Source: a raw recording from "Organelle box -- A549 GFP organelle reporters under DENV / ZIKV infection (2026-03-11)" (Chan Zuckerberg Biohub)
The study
Live A549 human lung adenocarcinoma cells, each well carrying one GFP-tagged organelle marker, were imaged in 3D every 6 h on a spinning-disk confocal: two uninfected replicate wells, one Dengue-infected well and one Zika-infected well per marker.

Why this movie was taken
It is one of 17 uninfected control fields for the LAMP1 marker (wells A2 and B2; this one is A2), collected for comparison with 9 Dengue and 9 Zika fields. It was not chosen for any event. Left panel: GFP-tagged LAMP1, a lysosome marker, shown in grey as a maximum projection that may not span the cells' whole depth; gamma 0.7, fixed contrast, brightest parts can saturate. Right panel: label-free phase of the same field, one plane, reconstructed from brightfield. Scale 0.353 µm per pixel (fluorescence is reduced in size). Only 4 frames, at 0, 6, 12 and 18 h after the first; in infected wells filming began a few hours after virus was added. No virus was added here. Cells can move, divide or detach unseen between frames. Bleaching, drift and focus are uncorrected; machine-predicted nucleus and membrane channels are not shown.

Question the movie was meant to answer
How do the LAMP1-GFP signal and the cells' number, shape and arrangement look over 18 h without infection, and does anything change?

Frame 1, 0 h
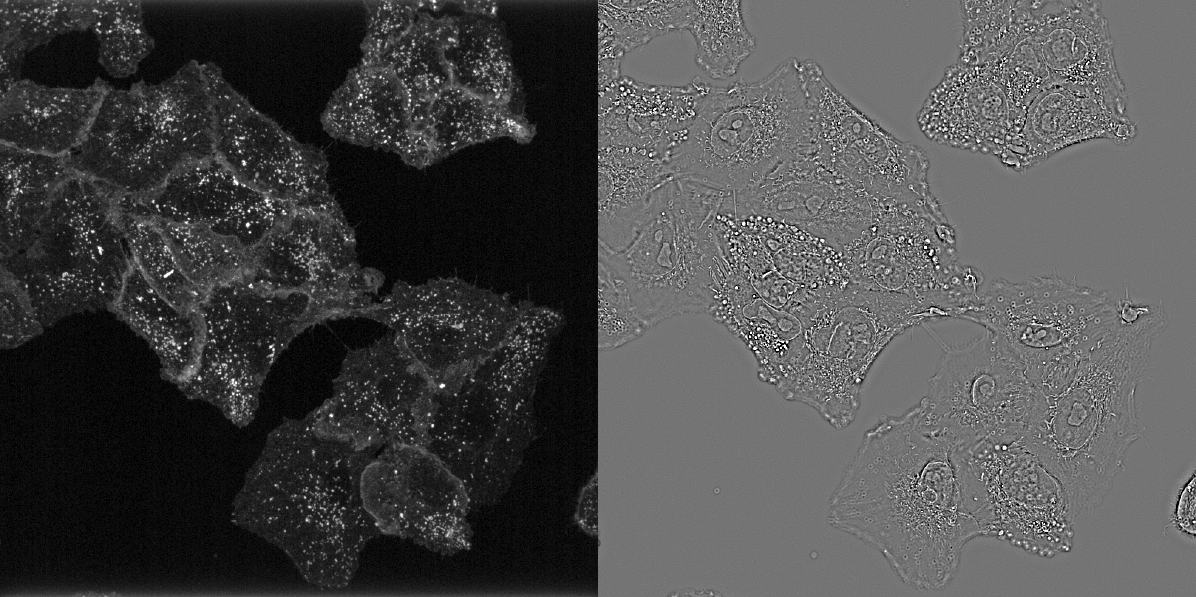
These A549 cells, a lung adenocarcinoma line with some alveolar type II character, are growing as spread epithelial islands in an apparently healthy interphase state. LAMP1 is a heavily glycosylated protein of the late endosome and lysosome membrane. It travels from the Golgi to lysosomes directly or via the plasma membrane, from which it is endocytosed. Microtubule motors then move lysosomes between the cell centre and the periphery. Dengue and Zika enter by endocytosis and fuse in acidic endosomes, so this uninfected well tests how much the compartment and the cells change on their own.

At 0 h, LAMP1-GFP marks many separate puncta in every cell, loosely gathered near the nucleus in some and scattered in others, so lysosomes are neither collapsed centrally nor grossly swollen. A fainter share outlines cell borders and fine protrusions, consistent with LAMP1 at the surface, where folded or overlapping membranes add signal.

The cells adhere closely within islands, and a narrow bridge joins two of them across bare substrate, leaving room to spread and divide. Phase shows mostly flat cells with intact nuclei and nucleoli and no obvious mitotic figures, although one thick, rounded cell sits at the right margin. Some cells are packed with refractile granules, probably lipid droplets or lamellar-body-like vesicles. One of these also holds a straight LAMP1 rod about 4 µm long that is refractile in phase too, perhaps a lysosome around a dense inclusion. Neighbours therefore already differ before any time has passed.

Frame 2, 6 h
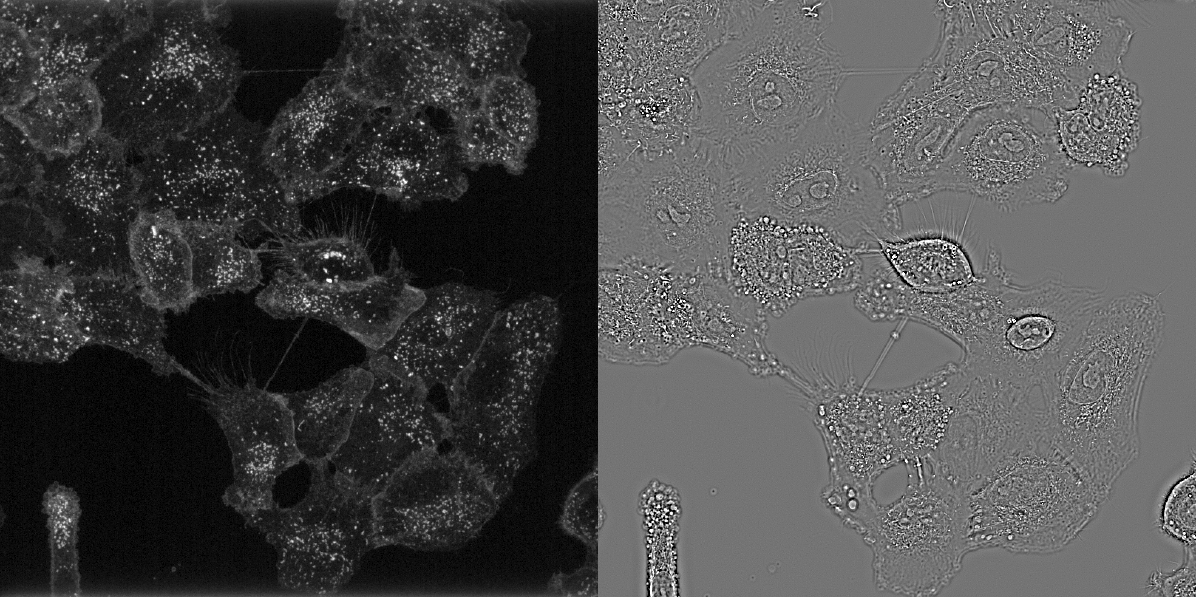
The islands have spread and rearranged, as motile A549 cells advance in some places and let go in others. Spreading outweighs retraction: cells cover about 65% of the field, up from 57% at 0 h. The upper-right island now abuts the main one, while a gap has opened toward the lower island. Fans of fine fibres fringe cells beside the gap, probably retraction fibres left at old adhesions. LAMP1-GFP labels them, supporting a surface pool. Thin straight tethers still span gaps between cells; stretched membrane is likely, though nanotubes cannot be excluded. A narrow cell has extended into the field from the lower margin.

One cell beside the gap has contracted into a thick, sharply edged body ringed by such fibres. Its lysosomes form a few large, bright clusters on opposite sides of a dark centre, roughly 9 µm apart, and no nuclear outline or nucleoli show in phase. These features suit mitosis, in which cells shed focal adhesions and round up on retraction fibres (PMC9106588), but it is lemon-shaped, no chromosomes are visible, and stress or partial detachment would also fit.

Elsewhere LAMP1 remains in separate puncta, now more gathered near the nucleus in several cells. A bright LAMP1 rod in what appears to be the same granule-rich cell suggests some unusual compartments last for hours. Such variation therefore needs no virus.

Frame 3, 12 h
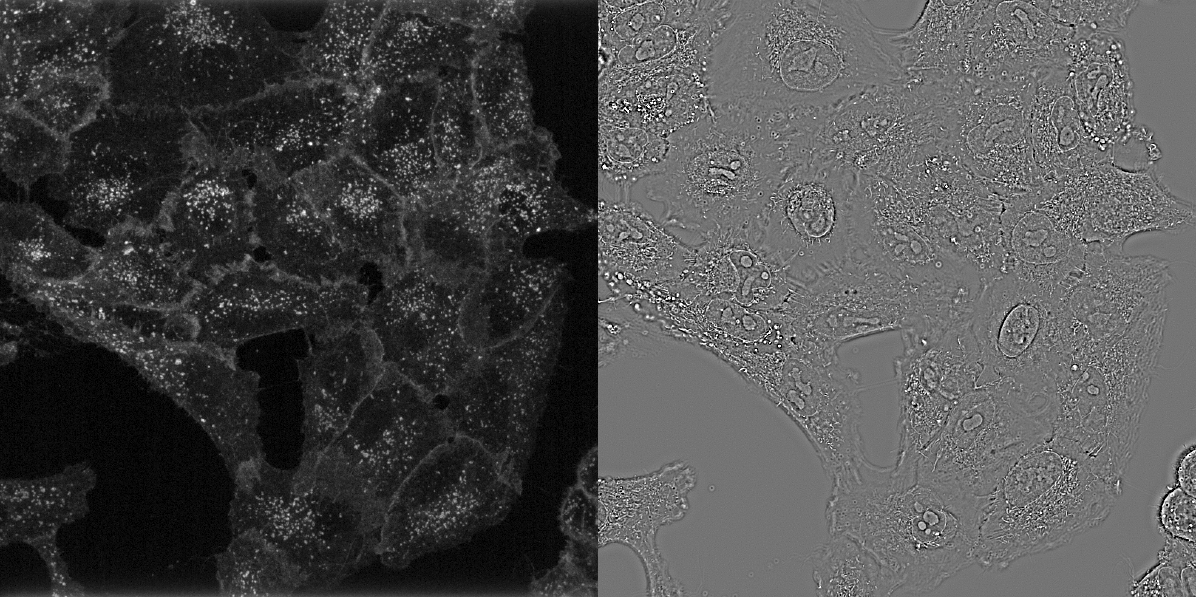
The islands have joined into a nearly continuous epithelial sheet covering about 77% of the field. Cells spread and crawled into the broad channel on the right and over much of the gap that was open at 6 h, leaving one hole of about 750 µm² and a few pinholes between them. Even this hole is not simply a remnant, since its lower part lies where cells stood at 6 h. Where retraction fibres and tethers stood, broad lamellae now meet or overlap, and ruffled, LAMP1-positive borders mark many contacts.

At the lower left the front has both retreated and advanced. It drew back by up to 25 µm near the margin, leaving fibres behind, but moved forward by about 10 µm farther along. The result is one long, smoothly concave edge, probably held taut by actomyosin. The narrow cell nearby has fanned out a broad lamella.

The contracted cell and its large LAMP1 clusters are gone. Flat cells with separate puncta fill the site, so it may have respread, divided or detached; 6 h steps cannot distinguish these. At the right margin two rounded cells touch where one was visible, compatible with division or arrival.

Several flattened cells now hold their lysosomes in compact juxtanuclear groups, probably reflecting more dynein-driven inward transport, though nutrient state or crowding could contribute. Uninfected cells therefore vary in this feature too.

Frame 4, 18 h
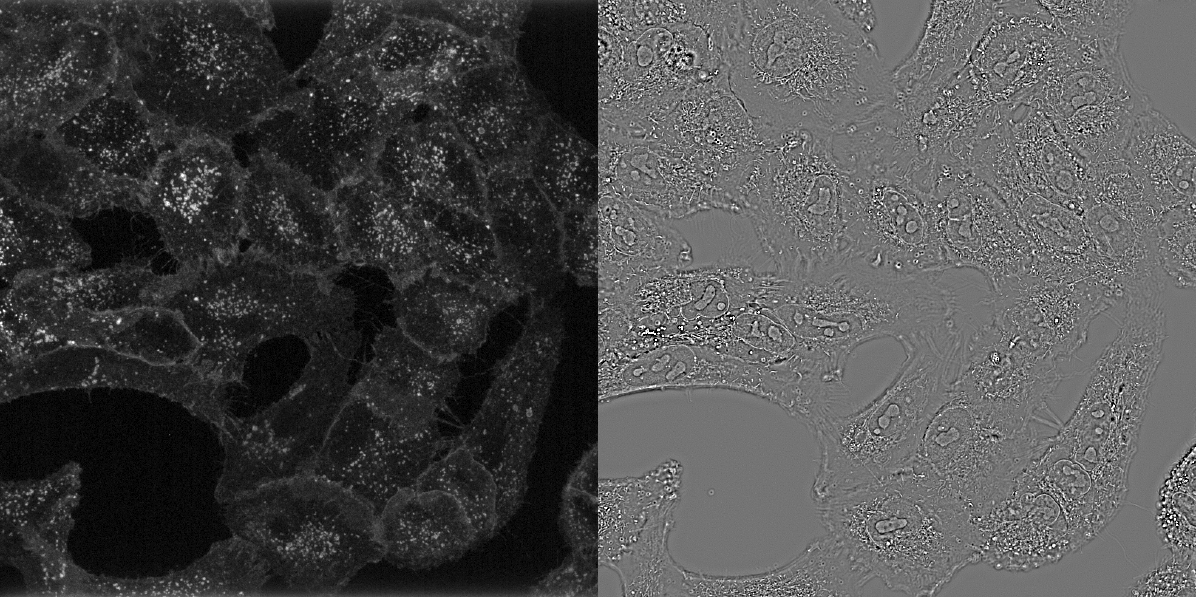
The epithelial sheet has loosened inside while it continues to spread outside. Cells have pulled apart at several contacts, opening a gap on the left and longer ones on the right, where one cell has drawn out into a spindle along the free edge. LAMP1-positive fibres again fringe these gaps, fitting retraction from still-attached adhesions. Enclosed gaps have nearly doubled in total area, yet cells now cover about 80% of the field. The older hole has shrunk by more than a third and rounded into a smooth oval, and the concave lower-left front has advanced by up to 40 µm, with a flat cell stretched along it. Purse-string contraction, which other epithelia favour at concave edges (PMC12527913), or crawling could drive both; actin is not labelled.

One cell at the lower edge has probably divided unseen. At 12 h it had a single large oval nucleus, roughly 23 by 16 µm. Two smaller adjoining cells now fill about the same site, each with a nucleus of about half that area in outline and its own LAMP1 puncta. A neighbour moving in is the main alternative.

Lysosome position fluctuates. Several groups that were compact at 12 h now look looser. What appears to be one of the same cells still holds a conspicuous group around its nucleus, with bodies no brighter than at 12 h and at most slightly larger.

Other nuclei remain intact, with no mitotic figure or widespread death. Gaps, retraction and lysosome clustering therefore arise without virus, and none alone would indicate infection.

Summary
A549 cells hold together through cell-cell adhesions while crawling on the substrate, so the arrangement of the epithelium shifts with the balance between spreading, contraction and cohesion. At 0 h they formed separate islands covering about 57% of the field. By 6 h (65%) these had spread and rearranged, leaving LAMP1-positive retraction fibres and tethers beside a gap, where one cell had contracted. By 12 h (77%) cells formed a nearly continuous sheet, and the contracted form was gone. By 18 h (80%) several internal contacts had reopened and one edge cell had become spindle-shaped, yet an older hole had shrunk and the lower-left front had advanced by up to 40 µm. One cell had probably divided.

Lysosomes, which motors carry along microtubules, stayed as separate LAMP1 puncta in most cells throughout. Several cells gathered them near the nucleus at 6 and 12 h, and many looked looser at 18 h; across the field, puncta clustering rose only slightly and then fell back. A fainter LAMP1 pool marked borders and fibres, fitting its known passage through the plasma membrane.

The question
Partly answered. Arrangement and shape clearly change in uninfected cells: islands (0 h), gap and contraction (6 h), near-closure (12 h), internal gaps with continued outward spreading (18 h). A speck on the bare substrate shifts by only about 2 µm, so this is cell movement rather than stage drift. LAMP1 remains punctate, with shifting juxtanuclear clustering (6 to 18 h) but no lasting field-wide redistribution. Visible nuclei rise from roughly 18 to about 27 by eye, but entry at the margins prevents a growth estimate. No mitotic figure is certain and there is no widespread death. Mean LAMP1 signal in cells falls by about a quarter, and by 9 to 22% in three other uninfected fields; bleaching, cell thinning or focus could cause this, so it does not measure LAMP1 amount. Covered area rose in two of those fields and fell slightly in the third, so spreading is not universal. Four frames from one field cannot show what is typical, or how infected cells differ.

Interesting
1. A LAMP1 rod about 4 µm long lies in what appears to be the same granule-rich cell at 0 and 6 h. At 0 h a refractile rod matches it in phase, which favours a lysosome around a crystal or other dense inclusion over a simple membrane fold; a tubular lysosome remains possible. Confidence that it persists is moderate. Dextran loading, the full 3D stack and correlative electron microscopy would separate these.

2. Refractile granules pack some cells at 0 and 6 h, mostly without matching bright LAMP1 bodies, and such cells look fewer within the sheet at 12 and 18 h. The granules may be lipid droplets being consumed, or the cells may have flattened or moved. Confidence is low. BODIPY and lamellar-body markers, with frequent tracking, would test this.

3. A cell at the lower edge with one large nucleus at 12 h is replaced at 18 h by two adjoining cells whose nuclei each have about half its area. Both carry LAMP1 puncta, so an unseen division that shared out the lysosomes is likely. Confidence is moderate, because a neighbour could have moved in. Imaging every few minutes with a DNA dye would settle this, and whether the cell that contracted at 6 h was mitotic.

